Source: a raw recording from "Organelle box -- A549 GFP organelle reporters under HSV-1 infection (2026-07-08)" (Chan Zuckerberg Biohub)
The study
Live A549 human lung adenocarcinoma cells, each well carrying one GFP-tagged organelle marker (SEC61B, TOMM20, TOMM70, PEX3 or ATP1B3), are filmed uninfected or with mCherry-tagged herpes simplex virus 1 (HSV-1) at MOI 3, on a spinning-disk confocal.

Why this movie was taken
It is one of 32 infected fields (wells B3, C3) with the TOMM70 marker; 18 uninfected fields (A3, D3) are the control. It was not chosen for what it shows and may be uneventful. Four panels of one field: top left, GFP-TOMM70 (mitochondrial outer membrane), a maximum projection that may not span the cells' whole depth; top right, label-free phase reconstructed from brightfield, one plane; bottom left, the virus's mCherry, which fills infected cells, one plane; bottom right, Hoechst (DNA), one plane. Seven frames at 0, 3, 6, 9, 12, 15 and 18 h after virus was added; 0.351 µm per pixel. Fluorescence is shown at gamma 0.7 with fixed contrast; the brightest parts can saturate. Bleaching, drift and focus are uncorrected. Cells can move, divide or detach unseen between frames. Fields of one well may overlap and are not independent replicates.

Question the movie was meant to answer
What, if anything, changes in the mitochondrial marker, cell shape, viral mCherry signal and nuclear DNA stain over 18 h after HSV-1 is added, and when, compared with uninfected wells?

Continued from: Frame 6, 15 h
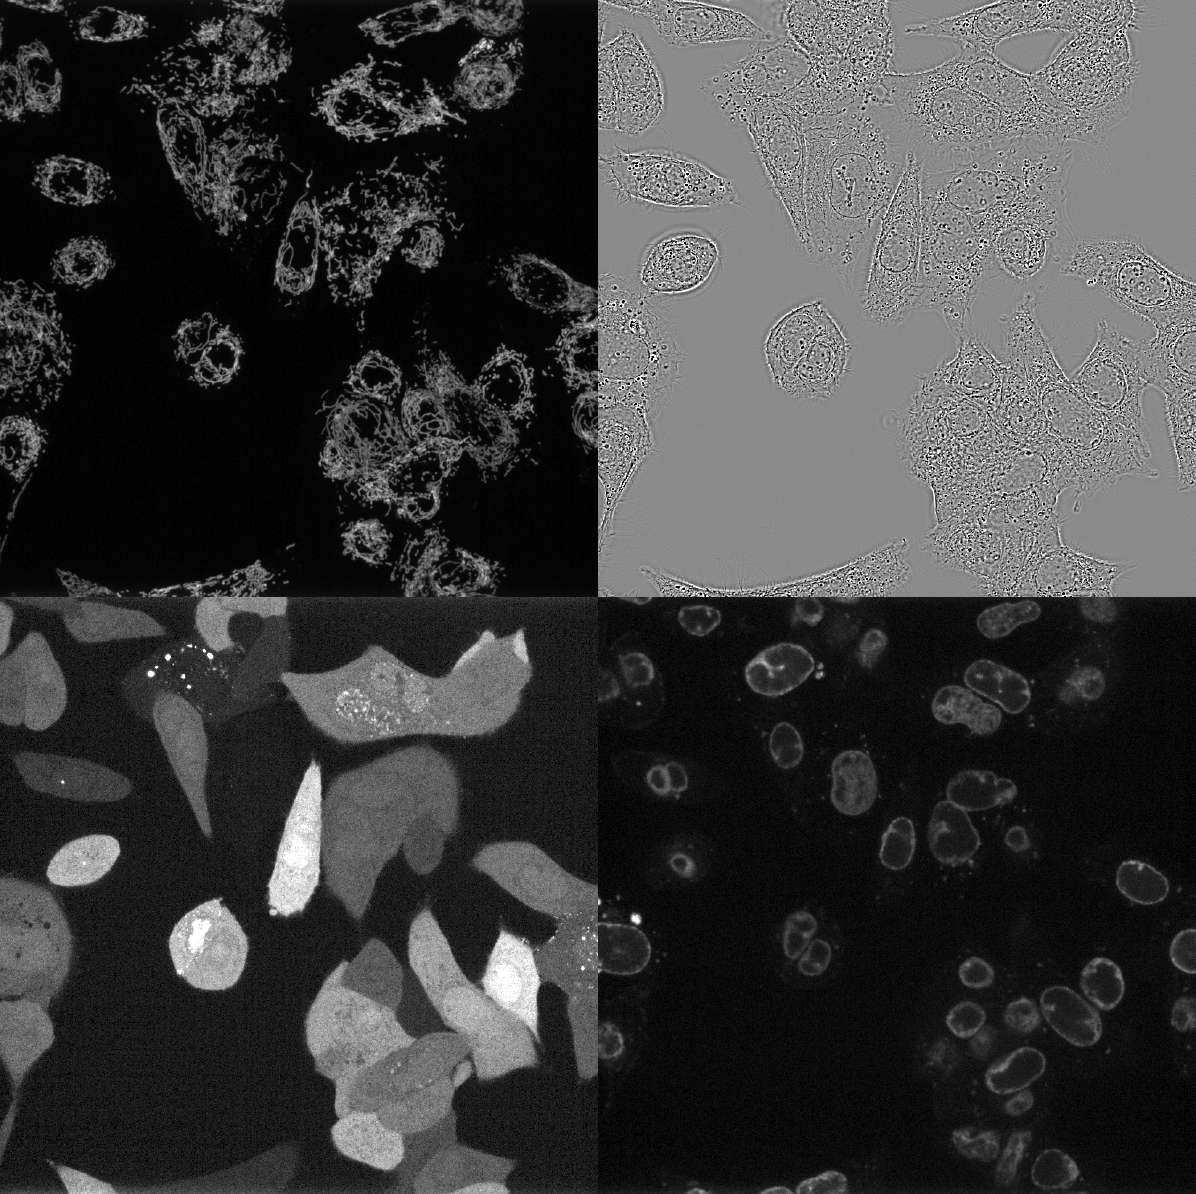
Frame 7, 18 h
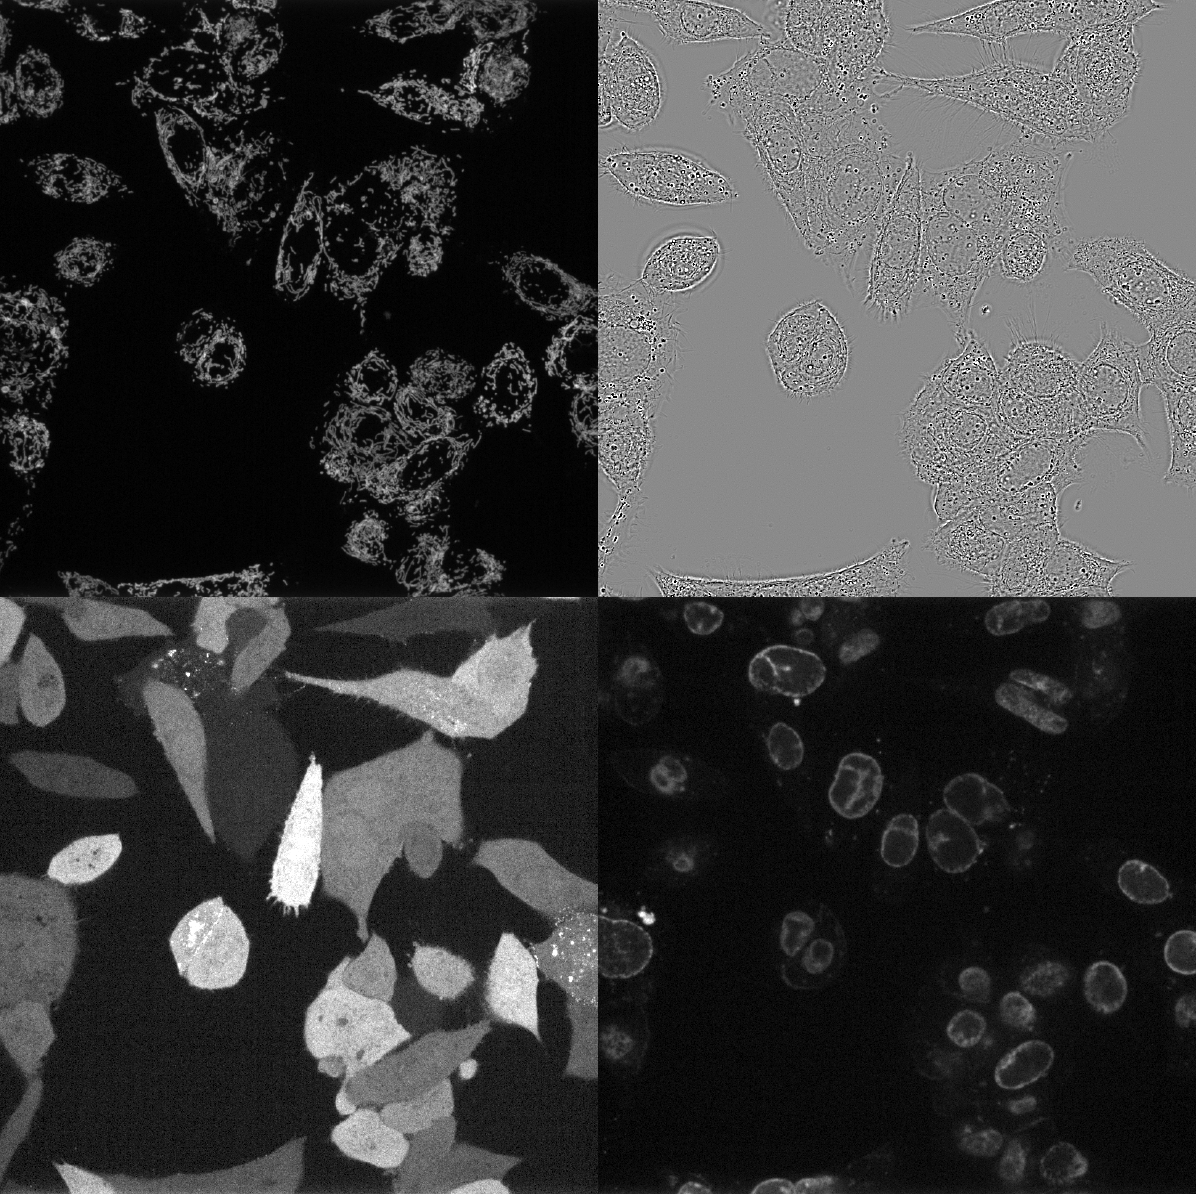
HSV-1 gene expression is still rising in late cells while some infected cells begin to contract. The large island cell that had only a trace of mCherry and fairly even chromatin now has clear though faint reporter, and its nucleus shows a Hoechst rim with internal strands, so chromatin reorganises even at low reporter levels. The elongated cell at the top right also turns weakly positive.

The large binucleate upper-island cell has withdrawn into a tapered body, its two nuclei now narrow and parallel; mCherry granules persist over and around them but are finer and stand out less. A lower-island cell has collapsed into a compact oval on retraction fibres. Virus-driven loss of adhesion or cytoskeletal tension is plausible, but most cells remain spread.

The apposed pair keeps a clear, puncta-lined border, while the other apparently fused upper-island cell still has even mCherry across its two nuclei, so fusion is selective. In the weak top-of-island cell, the large nuclear spots are now smaller and more numerous, which argues against steady coalescence.

Mitochondria are short in many spread cells and crowded in contracted ones, yet threads persist. Across the field they are far shorter than at 6 h; uninfected networks show no such swing, so the reversal is probably viral.

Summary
HSV-1 delivers its genome to the nucleus, where viral transcription and replication compete with host chromatin for space; mCherry reports the resulting viral gene expression. At 0 and 3 h every cell was at mCherry background, with ordinary interphase nuclei. mCherry appeared in a few cells at 6 h, about half at 9 h and nearly all by 12 h, then kept rising unevenly to 18 h. This spread probably reflects differences in dose and genome activation, with later infection from neighbours possible.

Chromatin formed a Hoechst rim around a dark interior in two nuclei at 6 h, in several at 9 h and in about half by 12 to 15 h, as expected if replication compartments push it outward. Mitochondria first lengthened, at 3 and 6 h, then became shorter and more scattered from 12 h in many spread cells. Cells retracted mainly between 3 and 9 h. By 12 h some neighbours had apparently fused. One cell divided by 6 h. Some infected cells contracted again by 18 h, but there was no widespread cell loss.

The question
The movie answers much of this when set beside three uninfected fields and two other infected ones. Reporter onset is clear: absent at 0 and 3 h, sparse at 6 h, widespread by 12 h; uninfected fields stay dark. Chromatin rims are convincing and infection-specific: few uninfected nuclei (at most about one in seven) measure as rim-bright at any time. Mitochondrial lengthening by 3 to 6 h and later shortening occur in all three infected fields, while uninfected networks change little; the 18 h lengths are only slightly below uninfected ones, so the reversal is the stronger evidence. HSV-1 elongated mitochondria in U2OS cells (PMC9262197) but fragmented them in a human THP-1 model (PMC8609356). Shape differs too: infected cells shrank from about 67 to 62% of this field, while uninfected cells spread from 68-79 to 87-97%, partly by dividing. TOMM70 and Hoechst also fade in uninfected wells, so most dimming is probably bleaching or dye loss. Fields are few, so these are consistent trends, not statistics.

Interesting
1. Chromatin change does not scale with mCherry. Rims appeared at 6 h in two cells near reporter background, and in the large island cell at 18 h with faint reporter. Replication may advance before much reporter accumulates. Confidence is moderate to high; label ICP8 or viral DNA and track single cells.

2. Neighbours appear to fuse between 9 and 12 h. A sharp mCherry border in the upper island vanished, leaving two nuclei in one even signal, and the weak-TOMM70 cell gained brighter mitochondria; another infected field of this well holds a multinucleate cell. The bridged daughters of 6 h also shared one outline at 9 h, from failed cytokinesis or fusion. Confidence in fusion is fairly high, in its mechanism low. Film with a membrane marker at minute intervals.

3. mCherry puncta gather inside the nucleus of some cells, including one near the top of the island with little diffuse reporter (12 to 18 h), while the right-edge cell has mostly cytoplasmic puncta. Viral assembly sites or tagged-protein aggregates are likely in the nucleus; uptake remains possible in the right-edge cell. Confidence in nuclear position is high, in identity low; test with capsid and lysosomal markers.

